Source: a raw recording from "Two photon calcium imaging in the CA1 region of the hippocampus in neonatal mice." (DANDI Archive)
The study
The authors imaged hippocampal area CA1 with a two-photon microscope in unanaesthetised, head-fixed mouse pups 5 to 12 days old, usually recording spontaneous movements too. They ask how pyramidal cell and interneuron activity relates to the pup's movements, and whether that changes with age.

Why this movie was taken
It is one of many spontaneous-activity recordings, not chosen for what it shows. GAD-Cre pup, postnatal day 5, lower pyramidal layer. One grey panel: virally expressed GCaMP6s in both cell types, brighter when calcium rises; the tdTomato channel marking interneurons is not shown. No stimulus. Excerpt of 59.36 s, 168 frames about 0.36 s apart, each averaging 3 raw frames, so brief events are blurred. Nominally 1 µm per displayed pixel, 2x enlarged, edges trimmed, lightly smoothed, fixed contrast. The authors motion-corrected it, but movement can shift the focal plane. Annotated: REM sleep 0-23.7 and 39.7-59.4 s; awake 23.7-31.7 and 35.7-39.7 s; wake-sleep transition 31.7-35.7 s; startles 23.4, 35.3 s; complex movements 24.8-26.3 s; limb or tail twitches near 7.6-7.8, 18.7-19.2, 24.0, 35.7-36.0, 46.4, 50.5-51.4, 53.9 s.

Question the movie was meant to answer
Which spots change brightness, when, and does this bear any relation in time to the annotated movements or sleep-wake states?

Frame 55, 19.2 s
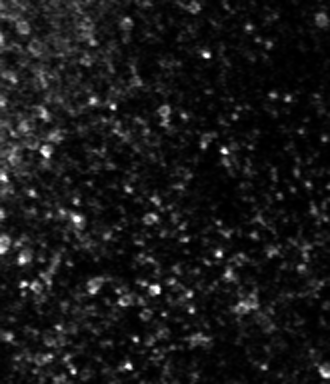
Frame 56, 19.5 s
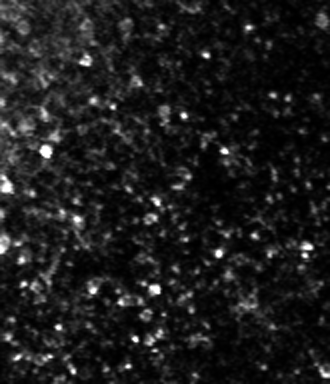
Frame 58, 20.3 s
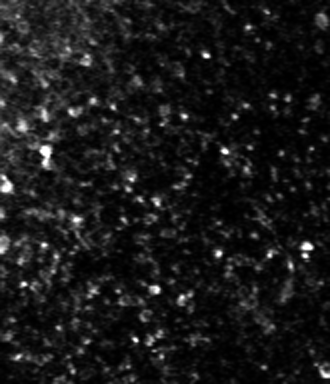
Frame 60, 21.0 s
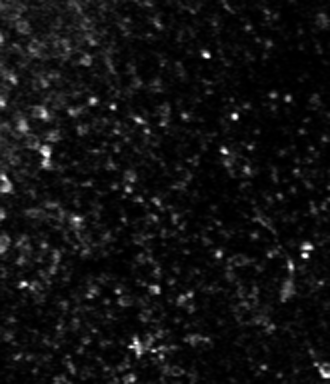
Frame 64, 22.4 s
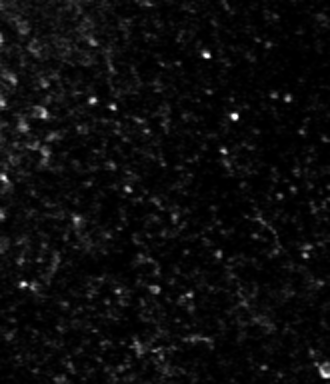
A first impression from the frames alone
The same small group of neighbouring somata appears to be recruited together in bursts two and four, but not as a group in the other bursts. Seen: at 19.2-19.5 s and again at 48.7-49.1 s, the brightest soma here lights up with three ring-shaped neighbours in what look like the same positions. In burst three (36.3 s) that soma saturates while the ring-shaped neighbours stay weak. In bursts one and five the group is not prominent. The notes report that burst membership overlaps only slightly above chance overall, but a field-wide count could hide one compact, repeating local group. Burst two contained a twitch and burst four had none immediately before it, so the group is not simply tied to movement. Inference: the cells may share afferents or be coupled. In other work, clonally related CA1 pyramidal cells preferentially receive common input in the early postnatal period, so lineage is one possible cause; gap junctions or a shared axon branch are others. Two repeats cannot exclude coincidence.

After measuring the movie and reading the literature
Five neighbouring hippocampal cells fire together twice
In a newborn mouse's hippocampus, one bright nerve cell and four neighbours lit up together in two of five activity bursts, but so many cells join each burst that chance could produce a similar cluster somewhere in the picture, and one minute cannot settle whether they form a real group.

Early CA1 is mostly quiet, broken by bursts in which many cells raise calcium together. This one-minute clip has five. The first reader saw one bright soma and its ring-shaped neighbours fire together in bursts two and four.

That is right. All five named cells are active in both bursts, at the same positions and with matching outlines, at 33 to 102 times baseline noise. Four of the five pass threshold in those two bursts only; the central soma also joins burst three, when the others stay dark, which rules out light spilling from it. Nothing shifted sideways, and sites bright at rest do not dim in these bursts as they do during the complex movements, though a small focus change is not formally excluded. Burst two follows twitches; burst four starts about 1.8 s after the last.

Whether the cells form a special unit cannot be decided here, because the full recording could not be tested. What could be tested does not support it. Burst two recruits 125 of 230 sites, burst four 67, and 36 join both; burst sizes predict 36.4. Around the central soma 7 of 14 sites join both, against 5.7 predicted from the local rates. When each cell's burst count and each burst's size are kept, as the first reader asked, a two-and-four cluster this large appears somewhere in 12 or 29% of shuffles, depending on threshold, and a repeat of any pattern in 29 or 63%. Compact sets of four equally correlated sites number 75, against 72 by chance. Clusters in the five other movies are no more common than multiple testing predicts (2 of 53 burst pairs).

Several results point the other way. At this exact place the group is unlikely (p 0.0005 to 0.02). Its exact pattern reaches 0.03 and 0.06 anywhere in the field under the rate-preserving shuffle. Joint sites slightly exceed that shuffle's expectation (36 against 31.1, p 0.087). The four neighbours switched on in the same left-to-right order twice, although the central soma changed rank and the field-wide order repeats only weakly (rho 0.30, p 0.077). The cluster test is also weak: planted groups with 60% joint membership were found about half the time, and this patch is at 50%.

Lineage, shared input and gap junctions are untested. In the passages I read, the source paper reports the bursts but no local-group analysis. The nearest study opened, PMC9762703, already reports weak distance dependence and recurring motifs in neonatal CA1. What remains is one example, compatible with chance, worth checking in bursts not used to choose it.

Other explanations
1. A stable local assembly with shared afferents or a GABAergic axon, about 20%. For: clean pattern in 4 of 4 ring cells; ring onset order R0, R1, R2, R3 in both bursts (54.2/54.6/55.1/56.0 and 137.0/137.4/137.7/138.2). Against: S moves from mid-order to first; over all 36 shared sites onset order repeats only at rho=0.30, p=0.077, and onset has no consistent relation to x or y; look-elsewhere tests above. Not excluded.

2. Coarse regional recruitment: a real contributor. Keeping 3x3 regional rates raises the expected local joint count from 2.2 to 3.5, against 7 observed. It does not explain all seven at this fixed place (p=0.015).

3. Shared lineage or gap junctions specifically, below 5%: untested. One channel cannot address lineage. Onset spread of about 0.5-0.65 s lends direct coupling no support, but GCaMP6s with 3-frame averaging is too slow to exclude it.

4. Focus shift, about 3%: no lateral shift, no dimming of resting-bright sites in bursts 2 and 4; small axial shifts not formally excluded.

5. Neuropil or light bleed from saturating S, below 3%: separate ring outlines; R0-R3 stay dark in burst 3 when S saturates; correlation survives neuropil subtraction.

6. Twitch-driven subset: 1 of 2 occurrences follows a twitch promptly; cannot tell.

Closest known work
Nearest, opened by passages: PMC9762703 (eLife 2022). Same: two-photon calcium imaging of bursts in neonatal mouse CA1 in vivo. It reports weak distance dependence of pairwise correlation in the first two postnatal weeks, horizontal confinement "weak or absent", near-random recruitment at P11, and recurring activation motifs at P3-4 (5.9 per field at P4, 17.8% repetition). Differs: Emx1+ pyramidal cells, P3-4/P10-12/P17-19, field-wide statistics; no single compact group in the passages read. Left as new: only one five-cell example at P5, statistically compatible with chance.

PMC9363116 (source, opened by passages): synchronous events at P5; no local-group analysis found.

PMC11489827 (search result, not opened): neonatal CA1 synchrony under chemogenetic silencing.

PMC5511369 (not opened): lineage-related electrical coupling of clustered neocortical interneurons; different cells and region.

PMC7162653 (not opened): connectivity of clonally related neocortical excitatory neurons; different region.

The work on clonally related CA1 pyramidal cells cited by the first reader was not found in the lineage searches; it stays an unchecked lead.

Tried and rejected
- A check's cluster counts used Boolean matrix products, so its cluster p values are void; recomputed with integers in checks. Only its plain counts, pair tables and distance z values are used.
- Fixed-location p values rejected as evidence: place and burst pair were chosen after seeing the data.
- Larger half of sites (N=116): 4 of 4 sites within 45 px of S are joint, and fixed-place p is 0.0003-0.015; but the largest 2-and-4 cluster is elsewhere, at (76,94) with 5, and anywhere p is 0.34-0.86. This filter dropped R1, whose half-max area (43) is just below the median (47).
- Radii 30-65 px give anywhere p 0.11-0.78; nearest-neighbour counts 0.74-0.94.
- Travelling onset across the field: not consistent. Repeated onset order in the five cells (9 of 10 pairs concordant) was chosen post hoc.
- Resting-bright sites as a focus check: only partly informative, since neuropil raises them in every burst.
- Limits: sites mix somata and small processes; 38 sites pass the same threshold in quiet windows against 230 in bursts; some displayed values are saturated.
- Raw-data handling: 3-frame averaging, smoothing and a fixed contrast could blur onset order, and saturation clips S, but could not create rings at the same places twice. Authors' motion correction could not produce it either, given no residual shift. Excerpting matters most: 504 of 12,500 raw frames give only five bursts, so a chance repeat can look like a rule.

